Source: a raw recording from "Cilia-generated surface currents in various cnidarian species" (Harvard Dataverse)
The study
The authors filmed live cnidarians of many groups (corals, anemones, octocorals, hydrozoans, jellyfish and others) after adding fluorescent beads, to trace any water movement along the body surface and compare species. There are usually three specimens or colonies per species, with no recorded treatments or controls.

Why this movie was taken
It is one of three colonies filmed for this species, a whip black coral (an unbranched axis bearing six-tentacled polyps). A concentrated suspension of 63-75 µm beads was applied; when is not recorded. Magnified colour video under red fluorescence lighting, single view. Beads are bright dots, clumps or clouds, and discs when out of focus; no tissue stain is recorded and cilia are not labelled. Orientation is unknown; the round black border is the edge of the optics. About 18 µm/pixel (inferred). 300 frames, 0.1668 s apart, 28.0 to 77.9 s of a 147 s video; one frame in 5 kept, margins cropped. Beads can also move by sinking, leftover flow or the animal's movements, and can stick in mucus; whole-view shifts and focus or brightness changes can come from the camera or operator.

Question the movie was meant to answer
Do beads move along the colony's surface, and if so where, in what direction and how fast?

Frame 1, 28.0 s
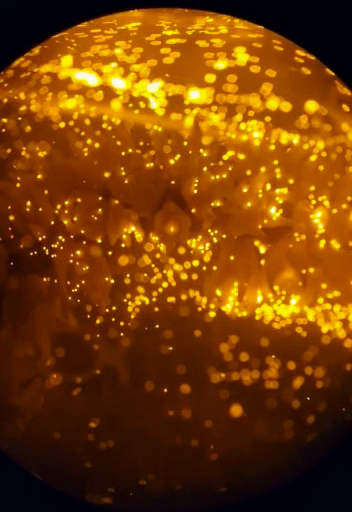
This colony is a living sheet of small polyps joined by thin tissue over an unbranched axis, which in black corals is a spiny skeleton of chitin and protein. Each polyp has six non-retractile tentacles around a mouth raised on an oral cone. In antipatharians generally, tentacles armed with stinging cells catch zooplankton, while mucus traps finer particles. Cilia on the surface epithelium can carry that mucus toward the mouth or off the colony, and could also stir the water next to the tissue. The beads test whether such transport exists here: steady, directed travel along tentacles, oral cones or the tissue between polyps would support it, whereas sinking, drift or muscular bending would move beads differently.

The polyps appear at least partly expanded, their translucent, tapering lobes crossing the middle of the view; a pale peak near the centre is probably an oral cone or a tentacle seen end-on. Beads already dot this tissue and crowd along the colony's lower margin and between neighbouring lobes, where they may be lodged in mucus, have simply settled, or have been delivered by flow. Blurred beads beyond the tissue lie at other depths, so they report little about its surface. One frame cannot show whether anything is being transported.

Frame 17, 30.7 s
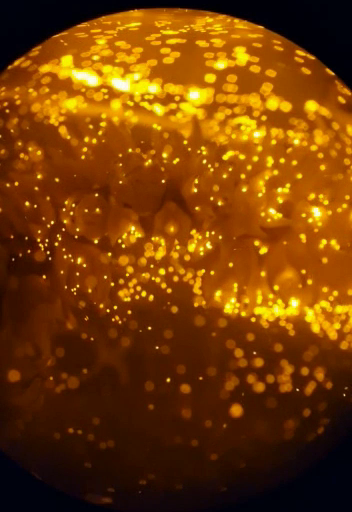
Water next to this colony is moving while the polyps hold still: the cone near the centre and its neighbours keep their shape and position, so neither muscular bending nor a shift of the view explains the bead travel. Below the cone, loose beads move several bead diameters back up toward the polyps, and some line up along the edge of a neighbouring lobe, apparently deflected around it. This is roughly 0.1-0.2 mm/s by the inferred scale. Over the polyps themselves the same sweep continues: most moving beads cross the tissue toward the opposite margin and along the colony, typically under 0.1 mm/s but up to 0.2-0.3 mm/s.

Many blurred beads beyond the lower margin drift the opposite way along the colony, while small sharp specks among them go against that drift, so the water is sheared between depths. Ciliary pumping could contribute, but leftover circulation from adding the beads would produce the same opposed streams, and nothing yet converges on a mouth. The dense lower-margin clump on the other side of that lobe barely moves, so these beads are probably lodged in mucus or settled in sheltered gaps between tentacles.

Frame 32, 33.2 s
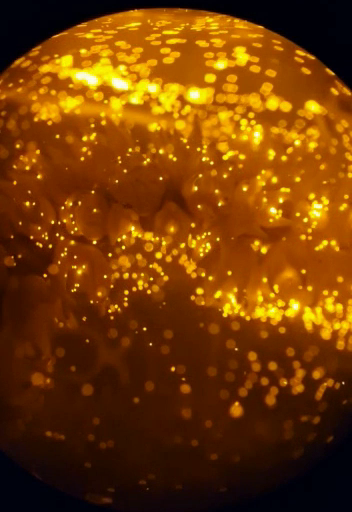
The current beneath the central polyp continues at similar strength, and it appears to run through the water rather than in a mucus layer on the tissue. The loose row of beads skirting the neighbouring lobe travels about 0.4 mm toward the polyps, roughly 0.15 mm/s by the inferred scale. Softer-focus beads slide past small sharp ones beside the cone that hardly move and are probably held on the tentacle or oral surface. The cone and lobes keep their shape, so muscle is not driving this.

Steady, local inflow is what ciliary pumping could produce, but a lingering eddy would look the same. The travelling beads crowd beneath the cone without visibly reaching a mouth, so feeding transport is not shown. Beyond the lower margin, some blurred beads are stationary, probably settled on another surface, while many others keep drifting along the colony. The lower-margin clump still stays largely in place.

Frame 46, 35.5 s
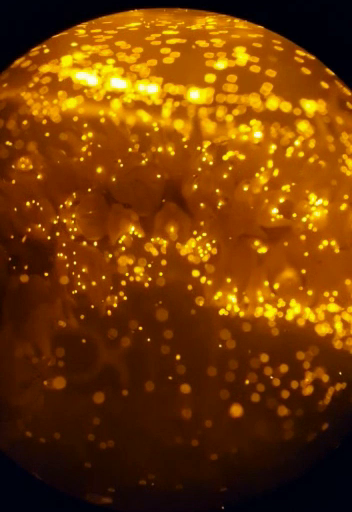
The inflow beside the central cone is now packing beads together, so water is probably slowing, turning or meeting tissue there. The loose row beside the neighbouring lobe climbs about another 0.3 mm (roughly 0.11-0.15 mm/s) and bunches over small sharp beads that hardly move. This overlap may be crowding at different depths or early capture in mucus. A bead at the foot of the row stays put while the one just above it advances, as expected if some beads are held on a surface while others ride the water.

Beyond the lower margin, a few blurred beads still travel along the colony at up to about 0.15-0.2 mm/s while small specks go the other way, and a sharp bead leaves a stationary blurred one and moves toward the polyps. The cone and lobes do not bend. Persistent inflow is compatible with ciliary pumping, but also with residual circulation, and no bead visibly enters a mouth.

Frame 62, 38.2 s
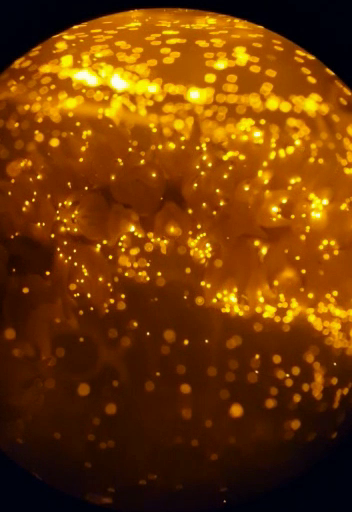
Most of the loose beads that crowded beside the central cone have moved on, so that crowding was mainly passing flow rather than lasting capture. What remains is a cluster of small, sharp beads that keeps its place, probably held in mucus or on the tip of a polyp part. The row feeding it has thinned to a few beads, while the one at its foot still has not moved, as expected if it is stuck.

Beyond the lower margin, a sharp bead climbs about half a millimetre toward the polyps (about 0.2 mm/s) while several blurred beads move along the colony and away from them at similar or slightly higher speed. Flow toward the tissue at one depth and away at another suggests recirculation, which ciliary pumping or leftover stirring could sustain. The cone and lobes hold their shape, and no bead visibly enters a mouth.

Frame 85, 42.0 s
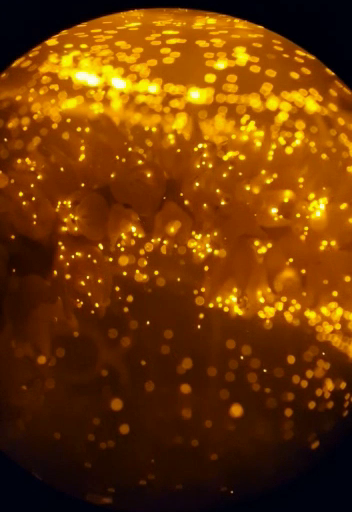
Water below the colony still runs toward the polyps, now clearly as several streams. One sharp bead rises about 0.65 mm at a steady 0.17 mm/s or so and ends at the edge of the lower-margin clump, where it overlaps a blurred bead that has not moved. Whether it has touched mucus or tissue cannot be told yet.

Closer to the central cone, a bead moving at about 0.15 mm/s and a slower speck at about 0.08 mm/s cross paths as both climb, one drifting each way along the colony, so they probably ride different layers. Meanwhile a large blurred bead moves away from the polyps at about 0.17 mm/s, strengthening the case for recirculation over simple sinking.

The cone and lobes do not bend, and most margin beads stay put. A lobe bordering a dark opening, away from the cone, gains a diffuse glow, probably beads behind or inside its translucent tissue. On the colony's opposite margin, a hazy cloud of beads has spread over the tissue edge, probably in a separate current. Steady speeds fit either ciliary pumping or leftover circulation; no bead visibly enters a mouth.

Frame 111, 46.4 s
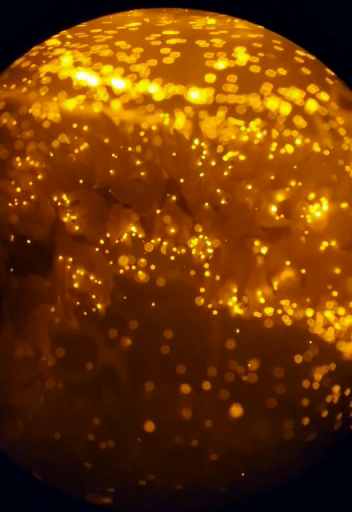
Beads on the polyp beside the dark gap begin to gather: from about 44.7 s a handful move inward over its surface, forming a ring about 0.3 mm across. Meanwhile, alongside the inflow toward the polyps, beads also stream along the colony. Starting at that polyp, at least two beads cross the gap one after the other at roughly 0.26 mm/s, faster than most beads tracked so far. A bead at the far side of the same gap stays put, so this is moving water, not a shift of the view. Water funnelled between polyps would speed up like this; cilia could drive it, but so could an eddy.

Below the colony, sharp beads still approach the tissue at about 0.1 mm/s, while a blurred bead moves steadily away and along the colony at about 0.17 mm/s, so the layered circulation persists without obvious decay.

In the lobe bordering the other dark opening, the diffuse glow shifts about 0.1 mm within the tissue outline, perhaps beads carried behind or inside it. A small tentacle movement or slipping mucus could explain the gathering; no polyp bends strongly, and no bead visibly enters a mouth.

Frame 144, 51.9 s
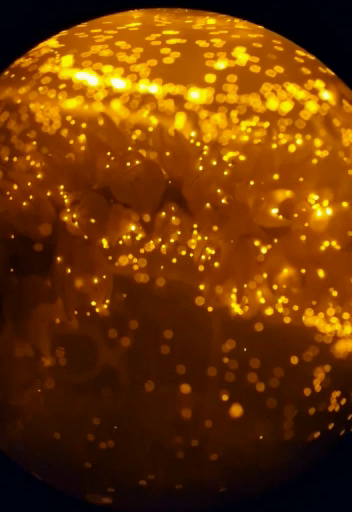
The polyp beside the dark gap gives the first good sign of feeding. The ring of beads on its surface, about 0.3 mm across, closes within roughly 1.5 s into one compact, bright clump at about 47.8 s. The clump then dims to a diffuse glow. At least two beads come out of it and slide about 0.4 mm to the polyp's tip at roughly 0.1 mm/s, while the remainder are gone from view by about 50 s. Beads at the same polyp's tip stay sharp, so a general focus change does not explain the loss. The polyp may be pulling part of a mucus-bound bolus into its mouth by cilia and muscle and losing or rejecting the rest. In other black corals, ciliary flow carries particles to the mouth and some are ejected again (PMC13319206). However, no mouth is resolved, and tissue folding over the beads could look the same.

Beside the central cone, the tight cluster I took as held loosens and spreads, while more beads now sit over the cone, so that retention was at least partly temporary. Below the colony, a sharp speck still approaches and a blurred bead recedes, both at about 0.13 mm/s, so the layered circulation continues.

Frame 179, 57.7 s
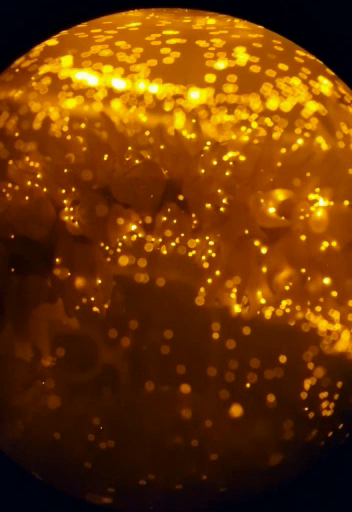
The colony now gives better evidence that it helps drive the inflow: beads speed up near its tissue. A sharp speck climbing about 0.7 mm accelerates from roughly 0.09 to 0.17 mm/s as it reaches the margin near the bead clump, and another bead rises at 0.06 then 0.1 mm/s. A dying eddy should slow against a wall, so cilia drawing water in become more plausible, although beads rising into a faster layer would look the same.

The inflow continues past the edge. Beads cross over the polyps at nearly 0.2 mm/s without stopping, while a bead leaves a small group nearby and travels back toward the margin at about 0.1 mm/s, so water or mucus over the tissue moves both ways. Farther out, a blurred bead recedes at only about 0.05 mm/s and slows, and others drift along the colony at about 0.04 mm/s. Most clumped beads remain in place, and no further gathering into a bolus is clear.

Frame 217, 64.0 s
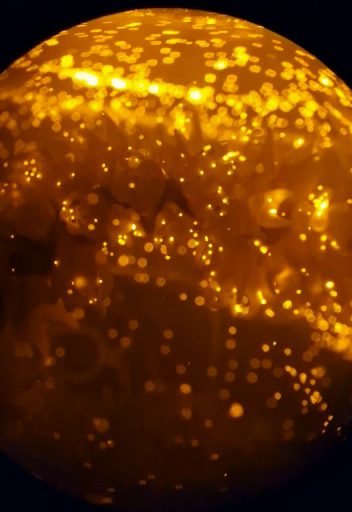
The colony's inflow persists, and the approaching water again speeds up near the tissue. A sharp speck climbs about 0.9 mm from open water, rising gradually from roughly 0.12 to 0.16 mm/s. It passes a blurred bead moving the other way along the colony at about 0.05 mm/s without deflecting it, so they probably lie at different depths. This repeated acceleration modestly favours ciliary pumping, although a sheared eddy could still produce it.

Water also leaves the tissue. A sharp bead below the group beside the central cone slides about 0.4 mm outward at roughly 0.07 mm/s, while a nearby blurred bead runs sideways along that edge at a similar speed, past one that stays put. This could be ciliary cleaning or simply return flow. Farther out, a blurred bead recedes steadily at about 0.15 mm/s, so the slowing I noted earlier was local.

The polyps barely bend, most clumped beads stay, and no new bolus forms.

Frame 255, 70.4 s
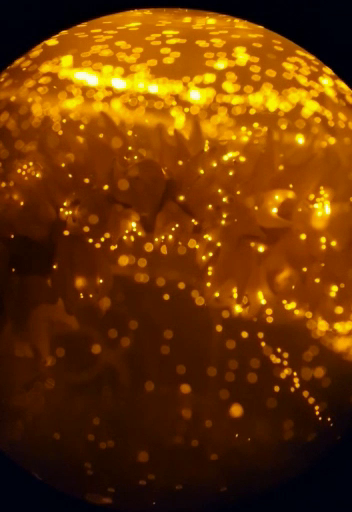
The inflow now draws loose beads into a narrow train aimed at the colony, but it slows and turns near the margin, which tempers the case for suction by the tissue. A broad group of beads below the margin stretches into a nearly single file, so neighbouring streamlines converge. Beads farther back climb at about 0.1 mm/s, those at the front make only about 0.07 mm/s, and one ahead of them glides mostly along the margin at about 0.04 mm/s. Ciliary currents could gather water and carry it sideways over the tissue, but an eddy meeting the colony would turn similarly.

A sharp speck beside the train reaches and crosses the margin at a steady 0.17 mm/s, so the speed-up I stressed earlier is not general and probably depends on depth. A blurred bead still recedes at about 0.16 mm/s, maintaining the return flow. Over the polyps, however, the sweep toward the opposite margin has weakened: the fastest beads move at only about 0.13 mm/s, and about a third of those with a clear direction now head back. Beads also line up along the lobe edge near the central cone, but the polyps barely bend and no capture is clear.

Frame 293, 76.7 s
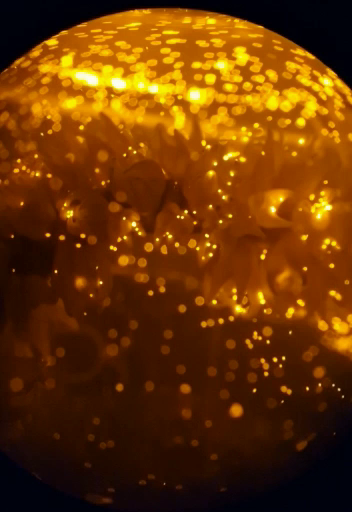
The flow approaching the colony shears the bead train apart, which suggests the narrow file I noted crossed layers moving in different directions, rather than being a jet focused by the tissue. The front beads veer at about 0.1 mm/s and form a row parallel to the margin. Sharper specks climb almost straight to it at about 0.12-0.15 mm/s, and at least one reaches the edge without a clear speed-up. The tail swings round to lie along the colony.

Blurred beads farther out recede at about 0.15 and 0.2 mm/s, so the return flow there is as strong as before. Over the polyps, movement is now slow and nearly evenly split between the two margins. Circulation that lasts in open water but fades over the tissue is not what steady ciliary driving alone would predict, so leftover motion remains a serious alternative.

On a polyp bordering the dark gap, next to the one that gathered beads earlier, about five beads spread over roughly 0.25 mm draw into a tight, bright clump by about 75 s. This could be the start of another mucus-bound bolus, though tentacle movement could also gather them; ingestion is not visible. Most margin clumps stay lodged, and the polyps barely bend.

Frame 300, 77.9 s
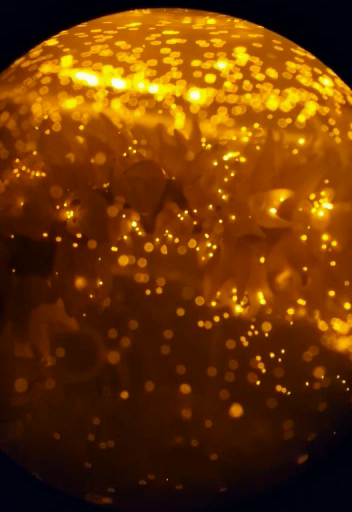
The water beside the colony keeps moving in layered streams, and one bead now travels outward over the tissue itself. Just inside the lower margin, it separates from a stationary neighbour and slides about 0.25 mm toward the edge and along the colony at roughly 0.2 mm/s. The neighbour is probably held in mucus; the mover could be carried by a ciliary cleaning current or by return flow just above the tissue.

Below the margin, the front row still glides along the colony at less than 0.1 mm/s. Beads behind it climb obliquely at about 0.13 mm/s and sharper specks at up to about 0.17, while blurred beads farther out recede at about 0.2. So short an interval cannot separate ciliary driving from residual motion.

One lobe above the margin changes outline slightly, perhaps a small muscular adjustment. The newer clump, on the second polyp bordering the dark gap, neither tightens nor disappears, so a second bolus remains unconfirmed.

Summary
Water around this black coral's polyps circulated in layers throughout, while the tissue held or released beads locally. At first most moving beads followed one sweep: up to the lower margin, across the polyps and on toward the opposite margin and along the colony, mostly at 0.05-0.2 mm/s by the inferred scale. Beyond the lower margin, other beads moved away or along the colony. Some streams sped up near the tissue (57.7, 64.0 s), but others slowed or turned (70.4, 76.7 s). Below the colony the flow did not clearly decay. Over the polyps it did: on one side of the view the faster beads slowed from about 0.2 to 0.1 mm/s, and after about 61 s movement toward the two margins was roughly balanced.

Beads crowding beside the central cone at 35.5 s had mostly moved on by 38.2 s. Beads also became much sparser, falling from 65 to 28 detected beneath the cone and from 57 to 35 along part of the lower margin, so my "lodged" clump lost many beads.

Between about 44.7 and 51.9 s, one polyp's beads gathered into a clump. At least two then slid out to its tip and the rest dimmed to a lasting glow, possibly mucus-bound feeding. A similar cluster tightened by about 75 s on a neighbouring polyp. Muscular movements were slow and local.

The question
Partly answered. Beads move beside and across the colony, early on mainly from open water toward and over the polyps at about 0.05-0.2 mm/s, with some crossing between polyps at 0.26 mm/s (46.4 s). Others move outward at about 0.05-0.2 mm/s, including one over the marginal tissue at 77.9 s, or sideways along the margin (70.4-77.9 s). The early direction over the polyps was consistent but did not last.

Stationary blurred beads rule out a shifting view as the explanation. In two other black corals, cilia drive near-surface flow averaging 0.27 and 0.34 mm/s, in vortices about 0.25-0.5 mm across (PMC13319206), so cilia could account for such speeds. But circulation here spans more than a millimetre and weakens over the tissue, and in the other two colonies of this species beads also run long smooth paths through open water, so leftover flow may contribute. Depth is unresolved and there is no bead-only control, so true surface transport and a ciliary source remain unproven. Gathering on one polyp is the best feeding evidence, but no bead visibly enters a mouth.

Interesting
1. One polyp closes a ring of beads into a clump in about three seconds, loses at least two beads toward its tip, and keeps a diffuse glow to 77.9 s. This could be a bolus partly swallowed, or beads covered by tissue. Confidence is high for gathering, low to moderate for ingestion. Side-on close-ups of a mouth, followed by dissection or clearing to find beads in the gut, would test it.

2. The tissue becomes much less bead-laden between 28.0 and 77.9 s, mostly by about 52 s, while the number of beads on a stationary surface beyond the opposite margin does not fall. Mucus shedding or ciliary cleaning could clear it, but so could the sweep of water carrying loose beads away. Confidence is high for thinning, low for cause. Bead counts on live, cilia-inhibited and dead colonies, with mucus staining, would help.

3. A lobe away from the central cone borders a dark opening that is already present at 28.0 s; from about 39 s it gains a diffuse glow that shifts and then persists. Beads may have been taken into the polyp, or may simply lie behind translucent tissue. Confidence is high for the glow, low for function. Refocusing through the lobe, and comparing polyps given beads, prey extract or plain seawater, would separate these.

